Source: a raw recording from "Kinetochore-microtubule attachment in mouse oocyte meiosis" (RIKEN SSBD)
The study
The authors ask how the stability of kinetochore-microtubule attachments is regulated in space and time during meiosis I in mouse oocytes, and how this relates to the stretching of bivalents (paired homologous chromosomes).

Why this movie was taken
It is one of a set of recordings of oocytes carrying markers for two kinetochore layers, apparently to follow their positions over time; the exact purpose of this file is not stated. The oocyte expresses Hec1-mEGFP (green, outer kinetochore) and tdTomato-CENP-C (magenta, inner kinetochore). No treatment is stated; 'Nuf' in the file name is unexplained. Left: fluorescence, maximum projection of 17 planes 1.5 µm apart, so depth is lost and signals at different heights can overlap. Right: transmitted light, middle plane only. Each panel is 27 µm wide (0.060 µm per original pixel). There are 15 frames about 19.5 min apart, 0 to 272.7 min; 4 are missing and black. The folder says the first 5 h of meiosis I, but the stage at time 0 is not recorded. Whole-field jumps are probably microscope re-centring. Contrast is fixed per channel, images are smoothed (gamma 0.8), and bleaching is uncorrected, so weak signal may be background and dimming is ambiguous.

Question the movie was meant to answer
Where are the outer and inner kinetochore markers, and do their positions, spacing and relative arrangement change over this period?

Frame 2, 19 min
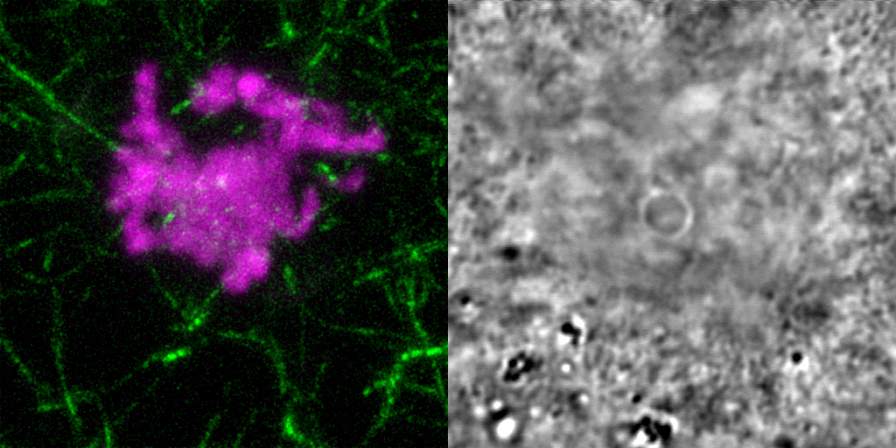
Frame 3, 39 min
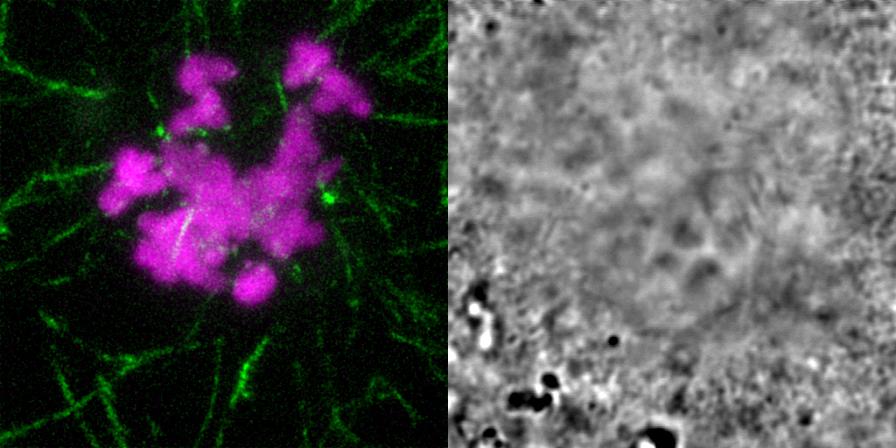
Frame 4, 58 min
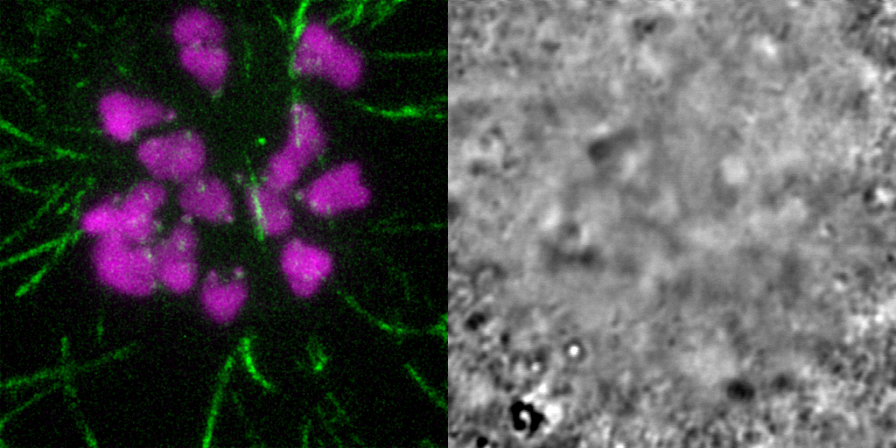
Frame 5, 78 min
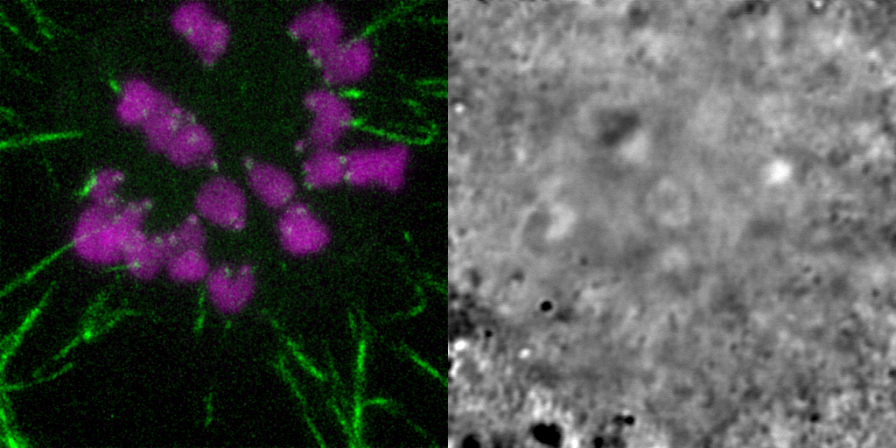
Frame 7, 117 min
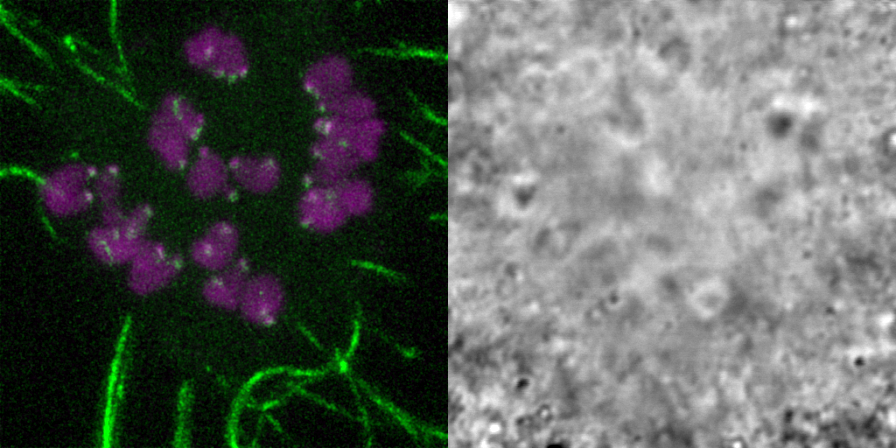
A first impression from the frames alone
Hec1 decorates cytoplasmic filaments but leaves the spindle region almost filament-free. Seen: Hec1-mEGFP strongly marks long cytoplasmic filaments. By 78-117 min these stop around the bivalent set, and at 195-273 min no Hec1 fibres run through the zone where aligned, stretched bivalents imply a bipolar spindle. If the filaments are microtubules, Hec1 binds cytoplasmic ones far better than spindle ones. Inference: a chromosome-centred activity such as Aurora kinase, known to lower Ndc80-microtubule affinity by phosphorylating the Hec1 tail, could strip non-kinetochore Hec1 near chromatin. Other readings are competition from spindle proteins, or filaments that are Hec1 assemblies or another polymer rather than microtubules.

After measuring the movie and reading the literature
Hec1 threads fade as the spindle forms
In four mouse egg cells filmed in early meiosis, bright threads of the fluorescent kinetochore protein Hec1 in the cytoplasm were sparse in the middle of the forming spindle, and in at least three of the four the surrounding threads later largely disappeared too; what the threads are made of, and why they go, was not tested.

What cannot be tested comes first. There is no tubulin marker, no nocodazole and no Hec1 mutant or Aurora inhibition in the set, so the movie cannot say whether the filaments are microtubules or why they go.

What is seen is narrower than the first report. In 4 of 4 early-MI oocytes Hec1-mEGFP marks long curved filaments in the cytoplasm. Before nuclear breakdown they lie outside the nucleus and in places meet at star-like foci, as microtubules from organising centres would. As bivalents individualise, the core of the forming spindle clears: in 14 of 15 frames with filaments around it, density more than 4 µm inside the haze zone was under half that 4-8 µm outside.

Several measurements go against a stronger claim. At equal distance from chromatin, density inside the zone was higher than outside in 12 of 24 frames, lower in 5 and equal in 7. Edge-crossing filaments may explain this, but exclusion from the whole zone is not shown. In early frames filaments overlie the chromosomes, and in L24 frames 3 and 4 the inside was denser. By 195-273 min the outside is nearly empty too in the main movie, as it becomes in L24 and by the end of L7, so the late frames show no special spindle poverty; L21 keeps filaments to the end.

The spindle zone also holds a green haze, matching the organelle-clear region. In MI the CENP-C channel shows a similar in/out ratio, so this may be soluble protein or glare. Only in L26 and MII does green clearly exceed red. The haze does not prove Hec1 on spindle microtubules.

The 25 µm maximum projection, smoothing and clipped black could hide dim fibres and inflate haze ratios. Pasted-in real fibres were found in 32 of 41 trials at full brightness but 13 of 40 at half. Projection could not create filaments, or a repeated void, in four movies.

The best account, about even odds, is that expressed Hec1 coats or bundles cytoplasmic microtubules that are lost, or lose Hec1, as the spindle forms. One MII rod persisting about 14 minutes argues that some are aggregates or over-stabilised bundles. Chromosome-centred Aurora stripping has a biochemical lead, but the distance-matched result and loss far from chromatin do not favour it.

The source paper was unreadable beyond its abstract. The nearest opened paper, PMC3659288, reports extranuclear Hec1 before breakdown and kinetochore foci after it. The filamentous form and its clearing are what remains, in tagged-Hec1 cells only.

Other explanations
(a) Chromosome-centred Aurora activity strips Hec1 (the reader's idea): about 10%. For: cleared core in 4 of 4 movies; tail phosphorylation lowers microtubule affinity; Hec1 is an Aurora target in mouse oocytes. Against: the chromatin-distance-matched test had more filament inside the zone in 12 of 24 frames, filaments approach within 1.5-5 µm of chromatin, and loss also occurs far from chromatin in 3 of 4 movies. The deciding tests (9A/9D Hec1, Aurora inhibition, tubulin) cannot be run here.
(b) Filaments are Hec1/Nuf2 polymers or aggregates: about 20%. For: the persistent MII rod; thickness. Against: network with aster-like foci along the nucleus in prophase.
(c) Geometric exclusion: a dense, organelle-free spindle pushes filaments aside. Compatible with (b) or the best explanation; transmitted texture is lower inside in 12 of 12 frames. Likely contributor; about 15% as main cause of the clearing.
(d) Projection, clipping or fixed display as sole cause: about 5%. They cannot create filaments or a core void in 4 movies, but can hide dim fibres and inflate haze ratios.
(e) Bleaching: not enough alone. In the main movie the haze did not fall (17.0 at frame 7, 17.2 at frame 15) while filaments went; it could add to filament dimming.

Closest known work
PMC3659288 (Gui & Homer 2013; opened, passages), nearest: at the GV stage most Hec1 in mouse oocytes lies outside the nucleus with cyclin B2, and forms clear kinetochore foci only after GVBD. Same: extranuclear, then kinetochore. Differs, and left as new here: filamentous form, cleared core, later loss, in oocytes expressing tagged Hec1.
PMC12056248 (opened, passages): HEC1-GFP in mouse oocytes and Aurora phosphorylation at kinetochores; no filaments in passages read.
PMC7054225 (opened, passages): review, phosphorylation lowers NDC80-microtubule affinity.
PMC10041653 (opened, passages): spindle Aurora A phosphorylates NDC80 at attached kinetochores in HeLa.
PMC7253481 and PMC12214816 (opened, passages): NDC80 constructs expressed in mouse oocytes; no filaments in passages read.
PMC3030568 (opened, passages): EGFP-Hec1 in human cells; spindle defects, no cytoplasmic filaments in passages read.

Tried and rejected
Chromatin-distance-matched density: came out against zone-wide exclusion (inside higher in 12 of 24 frames, lower in 5, equal in 7); reported, not discarded. Its inside band includes fibres crossing the haze edge, and the haze mask failed in L7 frame 6. Printouts of checks were cut, so late L21 and, in a check, L26 and MII filament values are unseen. Integrated haze vs filament signal: not used, because a maximum projection is not additive and black is clipped. First spike-in gave no output; rerun smaller in a check, main movie only, longest fibres left out, and at frame 15 recall was no better at half (5/12) than at quarter brightness (5/13). Haze as proof of Hec1 on spindle microtubules: rejected, because red gives similar MI ratios. MII polar caps: not used, red shows spots there too. Last literature search refused as over the limit.

